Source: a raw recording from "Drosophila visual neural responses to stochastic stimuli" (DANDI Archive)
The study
The authors change ion channel expression in single neuron types of the motion-detection circuit in the optic lobe of living fruit flies, and ask how the timing of excitatory and inhibitory inputs relates to the speed tuning of the direction-selective cells T4 (light edges) and T5 (dark edges).

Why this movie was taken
It is one of many recordings made to measure how individual cell types respond to visual stimuli, with or without a channel manipulation; it was not chosen for what it shows and may be uneventful. The fly is a female with RNAi against the potassium channel slowpoke in Mi1, a medulla neuron that excites T4. Mi1 neurons carry GCaMP6f (brighter when calcium rises), imaged by two-photon at 930 nm. One greyscale panel, fixed contrast, 1 px smoothing, enlarged 2x, possibly rotated or mirrored. The clip is a 59.69 s excerpt of a longer recording: 195 frames, each averaging 4 raw frames, about 0.31 s apart, assuming 13 Hz (the series header says 3 Hz, taken to be an error). The stored frames appear already motion-corrected, so black margins or jumps may appear; bleaching is not corrected. Stripes or uniform flicker are probably stray stimulus light. The stimulus shown during the clip and the scale are not recorded.

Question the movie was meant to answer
Does fluorescence in these Mi1 neurons change during the session, and if so when, where and how quickly?

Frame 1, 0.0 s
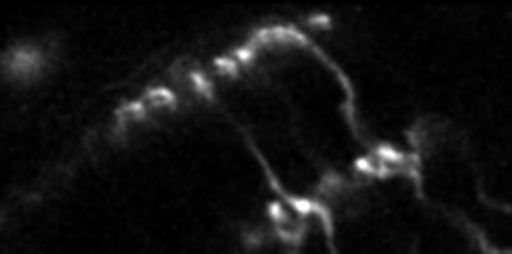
Mi1 is a columnar neuron, and roughly one in each medulla column samples a single point of the fly's visual field. In other work, its processes branch in layers M1 and M5, where the glutamatergic cell L1 inhibits it. Light reduces that inhibition, so Mi1 depolarizes to brightening and releases acetylcholine onto T4 dendrites in M10. Here slowpoke, a calcium-activated potassium channel, is targeted by RNAi. Losing it could weaken repolarization and change how long excitation, and the calcium following it, lasts, which would shift T4's speed tuning. GCaMP6f reports that calcium, more slowly than voltage.

The Mi1 neurons form a row of compact arbors along one curved layer, and thin neurites link parts of this row to knobby arbors in a second layer. Neurites continue beyond the second layer, so it is probably M5, leaving the outer row as M1 or M9/10. The orientation is not given. The hazy round spot beside the row may be an out-of-focus cell body.

The swellings outshine the neurites, as expected where membrane, indicator and perhaps calcium entry concentrate. A single frame cannot separate activity from expression or focal depth, so this is only a starting reference, not evidence of rest.

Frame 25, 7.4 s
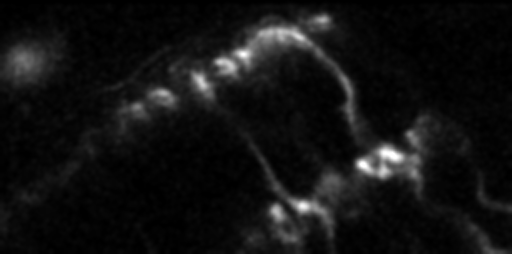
One Mi1 column loses signal while the others hold nearly steady, which is best read as calcium falling in a single cell. In one second-layer arbor, the two main swellings lose about a quarter of their signal by 3.7 s, recover by 4.9 s, then fall to roughly 70% of the starting level by 7.4 s. The neurite feeding them follows, and so does the second outer arbor from the far end, at the same moments. These distant branches probably belong to one Mi1 cell, whose M1 and M5 arbors would share a change in membrane potential. The brightest column, next to it, and the arbors near the bend change little.

Because each Mi1 samples its own point in space, calcium could fall here as L1 inhibition returns. Small axial movement contributes, since a faint fibre outside the outer row strengthens, but the fading neurite keeps its width rather than blurring. The endmost outer arbor dims without the 4.9 s recovery, so its change is separate. Without stimulus timing, none of this can be assigned to vision or to slowpoke loss.

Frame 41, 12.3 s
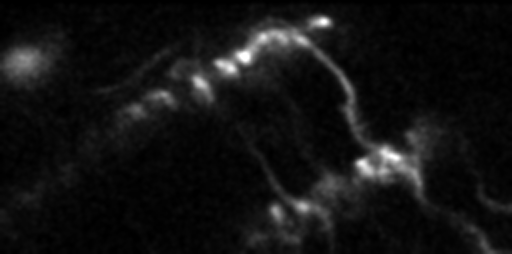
The same Mi1 column keeps losing signal, and by 10-12 s its second-layer swellings and its probable outer arbor, second from the far end, have both fallen to about half of their starting level. The neurite between the layers fades in step without broadening. A decline shared by distant branches of one column, but not by the brightest column or the arbors near the bend, fits calcium falling in that cell, for instance as local light fades and L1 inhibition strengthens. Small dips and partial recoveries ride on the decline, with the swellings lowest near 10.8 s.

A slow, slight axial drift probably runs alongside. Along the brightest column, the neurite becomes traceable right into its second-layer arbor, and the process leaving that arbor strengthens by 12.3 s, yet the arbor's own swellings stay about as bright. The fibre outside the outer row and the hazy round spot beside it strengthen too. The brighter outer-row spots at 12.3 s need to persist before they count as a response.

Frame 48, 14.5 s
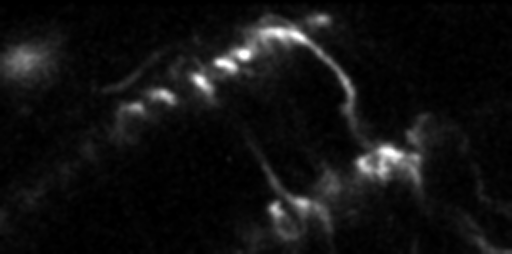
The outer-row Mi1 arbors brighten together, most strongly at the far end, and one column rises in both layers at once. The brighter spots at 12.3 s do not persist: the outer arbors dim and soften by 12.9-13.5 s, then gain from 13.8 to 14.5 s. The second arbor from the far end gains about a third between 13.5 and 14.5 s, and the same column's second-layer swellings and feeding neurite rise with it, so a loop of its branches shows more clearly. That points to a small calcium rise in this cell, at a pace within GCaMP6f's range; L1 could be releasing its inhibition at this column's point in space.

The wider brightening is less certain. Arbors nearer the bend gain only about a tenth, and they sharpen as they do so, as does the fibre outside the row, so part of it is probably a small shift of the brain. The brightest column's second-layer arbor does not brighten, and the process leaving it weakens.

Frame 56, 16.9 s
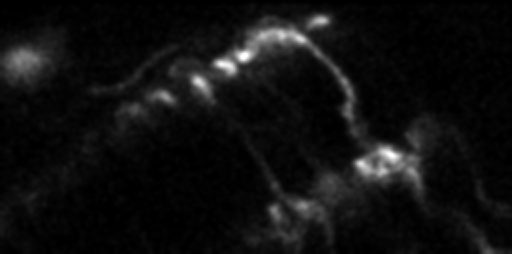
One Mi1 column completes a brief calcium-like rise and fall in both layers, while the rest of the population does not follow. Its second-layer swellings, their feeding neurite and the second outer arbor from the far end all peak at about 15.1-15.4 s, with the swellings roughly half brighter than at 13.5 s. They are back to that level or slightly below it by 16.9 s. A rise and fall over about three seconds suits a depolarization that outlasts GCaMP6f's own clearance, and the branches keep their outline and width as they fade. This is how one Mi1 cell would look if light briefly relieved its L1 inhibition, although no stimulus record is available to test that.

The endmost outer arbor and those near the bend weaken over the same interval, so the brightening at 14.5 s was not a lasting population response. The brightest column regains the process leaving its arbor and a very faint second neurite shows between the columns, so small focus shifts continue beneath the calcium change.

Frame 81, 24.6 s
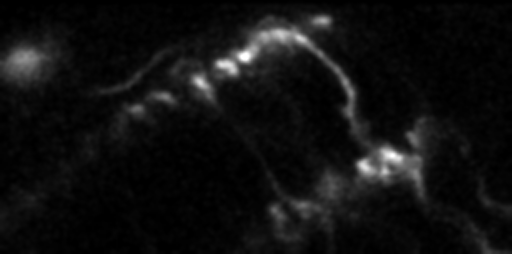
The Mi1 column that has been fading reaches a low, steady level by about 20-22 s and stays there to 24.6 s, probably because calcium in this cell has settled to a baseline. Its second-layer swellings and the second outer arbor from the far end are now near 30% of their starting signal, and the neurite between the layers near 20%. Stronger inhibition from L1 would hold Mi1 there, but bright signal at the start could equally have been the unusual state.

Smaller, faster fluctuations are mostly movement. By 22.2 s this arbor, its neurite, the fibre outside the outer row and the far-end arbors all soften together, and by 23.4-24.6 s they are crisp again in nearly the same form. Such joint softening without lasting loss fits the brain shifting slightly back and forth, perhaps from muscle or gut movements. The brightest column's second-layer swellings lose less than a tenth, giving no sign of activation or marked bleaching there; small responses could be hidden.

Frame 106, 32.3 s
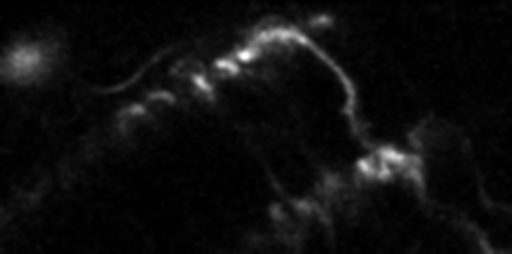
The Mi1 neurons show no clear calcium change between 24.6 and 32.3 s. The column that faded earlier stays at its low baseline in both layers, apart from slight flickers. Steady low fluorescence fits a cell held under inhibition, but it would look the same in a cell receiving no light change at all.

The outer-row arbors nearest the bend look broader at 25.8 s, compact at 28.3 s, softer at 31.1 s and crisp at 32.3 s, while their total signal varies by only about a tenth. One alternates between a solid comma and a ring with a dark centre. Calcium should change the total rather than redistribute it, so these are small shifts of the brain, as is the brief appearance of the low column's neurite at 31.1 s. The brightest column's second-layer arbor stays strong, but it and most other arbors have begun a slight, shared decline of roughly a tenth. Bleaching, loss of focus or falling calcium could all cause that.

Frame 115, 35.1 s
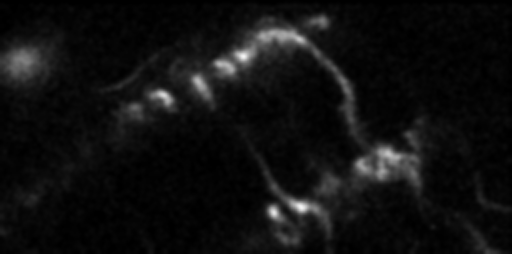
One Mi1 column switches on. After staying dim from 32.3 to 34.5 s, its second-layer swellings reach about 2.5 times that level within about 0.6 s, and the neurite feeding them and the process leaving them brighten too. In the outer row, the arbor second from the far end rises in the same frames by about the same factor. This is the arbor whose signal followed the second layer earlier, so the rise spans both layers of what is probably a single cell. That pace suits GCaMP6f, and local light could depolarize one column by relieving its L1 inhibition. The brightest column's arbor and the arbors near the bend do not join in, and the endmost outer arbor does not rise.

The brain also moves slightly: the picture shifts sideways a little, and the process leaving the brightest arbor dims. But a loss of focus large enough to have hidden this column should have broadened its neurite, which was just as narrow when dim. Calcium is therefore the better explanation.

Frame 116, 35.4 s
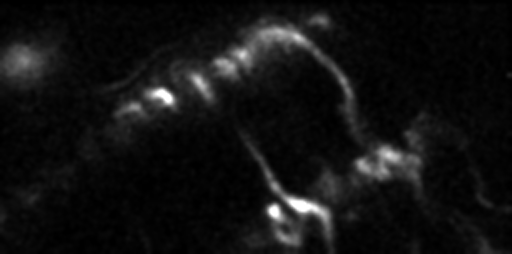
The same Mi1 column keeps brightening, which strengthens the case for a calcium rise through a whole cell. Within about 0.3 s its second-layer swellings and its probable outer arbor, second from the far end, each gain another 70% or so, while the feeding neurite and the process leaving the arbor more than double. The second-layer arbor now outshines that of the formerly brightest column. If L1's inhibition were relieved at this column's point in space, Mi1 would depolarize and calcium would enter in both its M1 and M5 arbors, as seen here.

The branches keep their outline and width as they brighten, unlike a cell coming into focus. The formerly brightest column's arbor and the arbors near the bend change by only a few per cent, so the shift that accompanies the rise is too small to produce it. The outer arbor toward which the active neurite points gains about a tenth, and the endmost arbor starts to rise, perhaps because adjacent columns receive some of the same drive. The decay remains to be seen.

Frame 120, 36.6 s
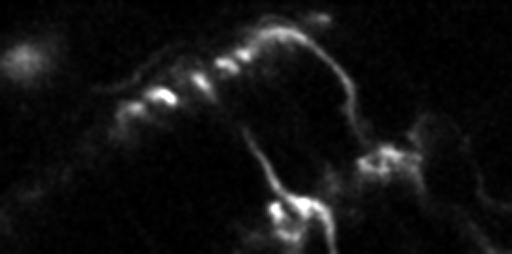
The active Mi1 column peaks at about 35.7 s and stays high, consistent with sustained depolarization of one cell. Its swellings and its outer arbor, second from the far end, reach about four times their level before 34.5 s, at the display's limit, so the true peak is higher; the neurite, which is not at that limit, rises nearly eightfold. By 36.6 s the neurite and outer arbor have lost only about a tenth. Continued drive would keep calcium entering, and weaker repolarization without slowpoke could prolong it, but nothing here separates that from an unmanipulated cell.

The outer arbors on either side respond less: the endmost doubles at 35.7 s and then starts to fall, and the one nearer the bend gains about a third before easing. Adjacent columns may share part of the drive, although spread of light from the brightest arbor or a slight shift could contribute. The rest of the row and the formerly brightest second-layer arbor do not gain. The active neurite keeps its width, so the apparent thickening of the swellings is mostly display saturation.

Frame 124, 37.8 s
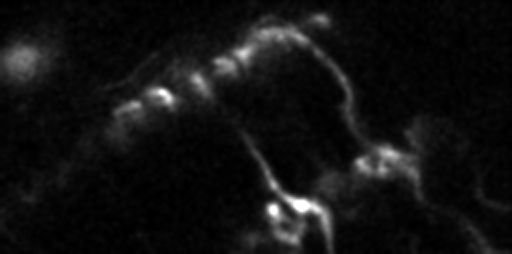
The active Mi1 column begins a partial decay from its peak. Between 36.6 and 37.8 s its feeding neurite loses about a tenth, and the process leaving the arbor and the second outer arbor from the far end lose about a fifth. The largest second-layer swelling stays near the display's maximum, which hides any modest decline there. In other work, Mi1 calcium answers a light step with a peak that decays to a plateau within about 2 s (PMC6845231), so this early fall with much signal remaining resembles a step response, perhaps to sustained brightening at this column. Excitation prolonged by slowpoke loss is also possible, and this movie cannot separate the two.

The outer arbors near the bend also lose roughly a tenth to a fifth, and the endmost arbor drifts down, while the formerly brightest second-layer arbor barely changes. Their compact spots broaden as they dim and a process leaving the formerly brightest arbor becomes traceable, so a small shift of the brain probably adds to these wider changes.

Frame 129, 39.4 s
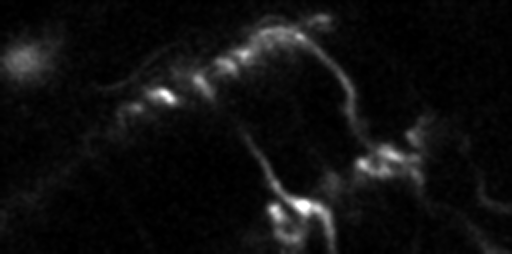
The active Mi1 column settles onto a plateau, as expected if its depolarization continues at a lower level. Between 37.8 and 39.4 s its feeding neurite and small second-layer swelling each lose about a fifth, leaving the neurite at about 60% of its 35.7 s peak. The process leaving the arbor and the second outer arbor from the far end are almost steady from about 38.5 s. The largest swelling remains partly at the display's maximum, so it understates the decline. Both layers still follow each other, and their outlines are unchanged, which supports one cell's calcium over a shift in depth.

The endmost outer arbor behaves differently: it halves, mostly by 38.5 s, and shrinks to a small spot, although its rise at 35.7 s coincided with the active column's peak. An adjacent column could have had a briefer response, but its shape changes too, so movement may contribute. A side branch sharpens beside the formerly brightest arbor by 39.4 s, another sign of slight shifts. Nothing here isolates an effect of slowpoke loss.

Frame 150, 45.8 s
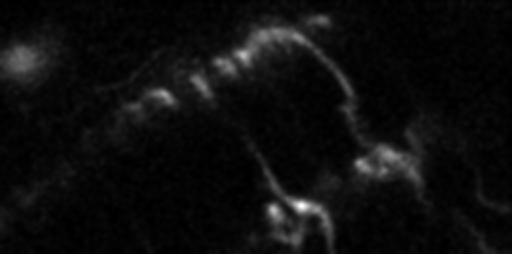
The active Mi1 column holds its plateau to about 43 s, then loses roughly a third to a half of its signal by 45.8 s. Small rises at 41.5 s and near 43.1 s appear in both its layers and in the neurite between them, so its drive probably fluctuates. From 43.4 s the second-layer swellings dim by about a third, and the feeding neurite and the second outer arbor from the far end by about half. All keep their outlines, and the neurite keeps its width, so falling calcium explains this better than defocus. GCaMP6f releases calcium at about 1-5 per second near room temperature (PMC5138832), so a decline over two to three seconds means that drive is waning or calcium is cleared slowly. Slow clearance after slowpoke loss is only a guess.

The other arbors, including the formerly brightest, also lose up to a fifth over this interval, too little to account for the active column's fall. That column's side branch blurs at 41.5-42.5 s, reappears at 43.7 s and blurs again, so slight movement continues.

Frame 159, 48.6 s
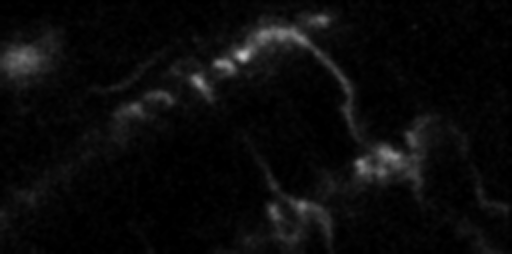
The active Mi1 column shuts down, about 11-12 s after its rise began. Its largest second-layer swelling is slightly brighter at 46.2 s, then loses about half of its remaining raised signal in roughly a second and most of the rest by 48.6 s. The small swelling, feeding neurite, exiting process and the second outer arbor from the far end fall with it, each to less than half. If L1 inhibition returned at this column's point in space, calcium entry would stop in both arbors together. The fall is somewhat slower than GCaMP6f alone should impose, so calcium itself probably took about a second to clear; without the stimulus, this is not a measure of repolarization without slowpoke.

The branches fade in place without broadening. Other arbors lose only about 15% over the same time and the endmost hardly changes, so neither defocus nor the gradual dimming of the whole field explains the shutdown. The fibre outside the row becomes clearer from 47.4 s, a sign of a slight shift.

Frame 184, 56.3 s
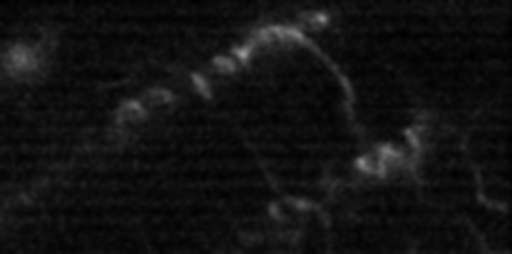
The Mi1 neurons show no shared calcium rise when stray light, probably from the stimulus, appears. A striped background lifts across the tissue between 54.2 and 55.1 s and persists at 56.3 s, so the visual display has probably come on or brightened. Light should relieve L1 inhibition and depolarize Mi1, yet with this added background removed the main arbors change by only about a tenth. These columns may not view the lit region, or a response was too small to see; slowpoke loss is not shown to abolish it.

Instead, the population has dimmed. By 52-54 s the brightest column, its neurite, the arbors near the bend and the hazy round spot are all near half of their level at 24-28 s, without broadening. Such a similar loss everywhere could be bleaching or a loss of optical signal as easily as falling calcium. The column active earlier is back near its low baseline. The endmost outer arbor brightens to a hook at 53.5-53.8 s, before the stripes, and the side branch beside the brightest arbor sharpens most at 54.8-55.1 s, so slight movement continues.

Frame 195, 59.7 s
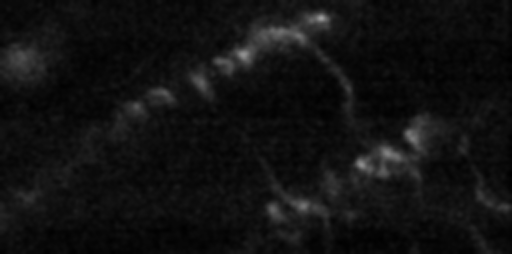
Two Mi1 columns brighten in the second layer together as the clip ends, but this is probably mostly a change in depth. The brightest column's arbor is dim and soft from 57.8 to 59.1 s, then by 59.7 s its zigzag branches, the swelling beside it, and the neighbouring arbor with its neurite all gain signal. A shared depolarization could do this at GCaMP6f's pace. However, the brightest column's own neurite thins at the same time, the swelling beside it doubles, and the outer arbors gain little.

The stripes of stray light weaken by 59.7 s, but the lifted background remains, so the display is probably still lit. A late ON response therefore cannot be excluded, and its decay cannot be tested. Over the session, every main arbor except the one that switched on near 34.5 s followed the same course, steady and then gradually dimming by more than half. That single column's rise in both layers, its plateau and its fall by 48.6 s are the best evidence of calcium, and no effect of slowpoke loss can be read from them.

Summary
Mi1 neurons sample single points of the visual field. In other work, light relieves their inhibition by L1, and depolarized Mi1 excites T4; GCaMP6f reports the accompanying calcium. Here an outer row of Mi1 arbors is linked by neurites to a second layer, probably M5.

No calcium transient sweeps the columns. Instead, one column changes in both layers at once: its second-layer arbor, the neurite feeding it, the process leaving it and the second outer arbor from the far end rise and fall together. It is bright at 0.0 s, falls to a low level by about 20 s with small rises near 4.9 and 15.4 s, and switches on from 34.5 s to a peak at 35.7 s. It partly decays to a plateau, then fades from about 43 s and is mostly off by 48.6 s. Its branches stay equally narrow whether bright or dim, so calcium in a single cell explains this better than movement in depth. The brightest column does not join in.

Slight movements of the brain sharpen and soften many branches but change total signal little. From about 26 s the other arbors, and probably a cell body, also dim, to about half by 52-54 s, from bleaching, optical loss or lower calcium. Probable stimulus light from 54.2 s to the end evokes no obvious shared increase. Slowpoke loss cannot be assessed from this recording alone.

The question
Yes. Fluorescence changes in two ways. In one column, the second-layer swellings and the linked outer arbor rise about fourfold, and the neurite nearly eightfold, between 34.5 and 35.7 s. They ease to a plateau by about 39 s, fade from 43 s and lose most of what remains between 46.2 and 48.6 s. The same column had declined from 0 to 20 s. The 16.9, 35.4, 39.4 and 48.6 s frames show this column off, on, on and off again with the same outline. Calcium is the likely cause, because the change spans distant branches of one probable cell, reverses, and involves no blurring, while other cells keep their fine structure. The second change is a slow dimming across the field by about half between 26 and 54 s, whose cause is not shown. Without stimulus timing, neither change can be called a visual response.

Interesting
1. The active column stays raised for about 11 s, with an early decay to a plateau. Mi1 in other work also answers a light step with a peak and then a plateau (PMC6845231), so this may be sustained local drive; excitation prolonged by weaker repolarization is possible. In a clip from a control fly, an arbor also brightened alone and in place for several seconds, so isolated events do not require slowpoke loss. Confidence that this is calcium is fairly high; in its cause, low. Logged stimuli, more control flies and voltage imaging would test it.

2. At the 35.7 s peak, the outer arbors on either side of the active one also rise, one about twofold and briefly, the other by about a third. Adjacent Mi1 columns may share part of the same drive, or light may spread from the brightest arbor. Confidence is low. Small bars or spots stepped across the columns, with volumetric imaging, would separate these.

3. The shared dimming starts only after about 26 s of steady signal and affects arbors, a neurite and the hazy round spot alike. Simple bleaching should start at once, so loss of optical signal or a common fall in calcium are alternatives. Confidence is low. A calcium-insensitive red marker would tell them apart.

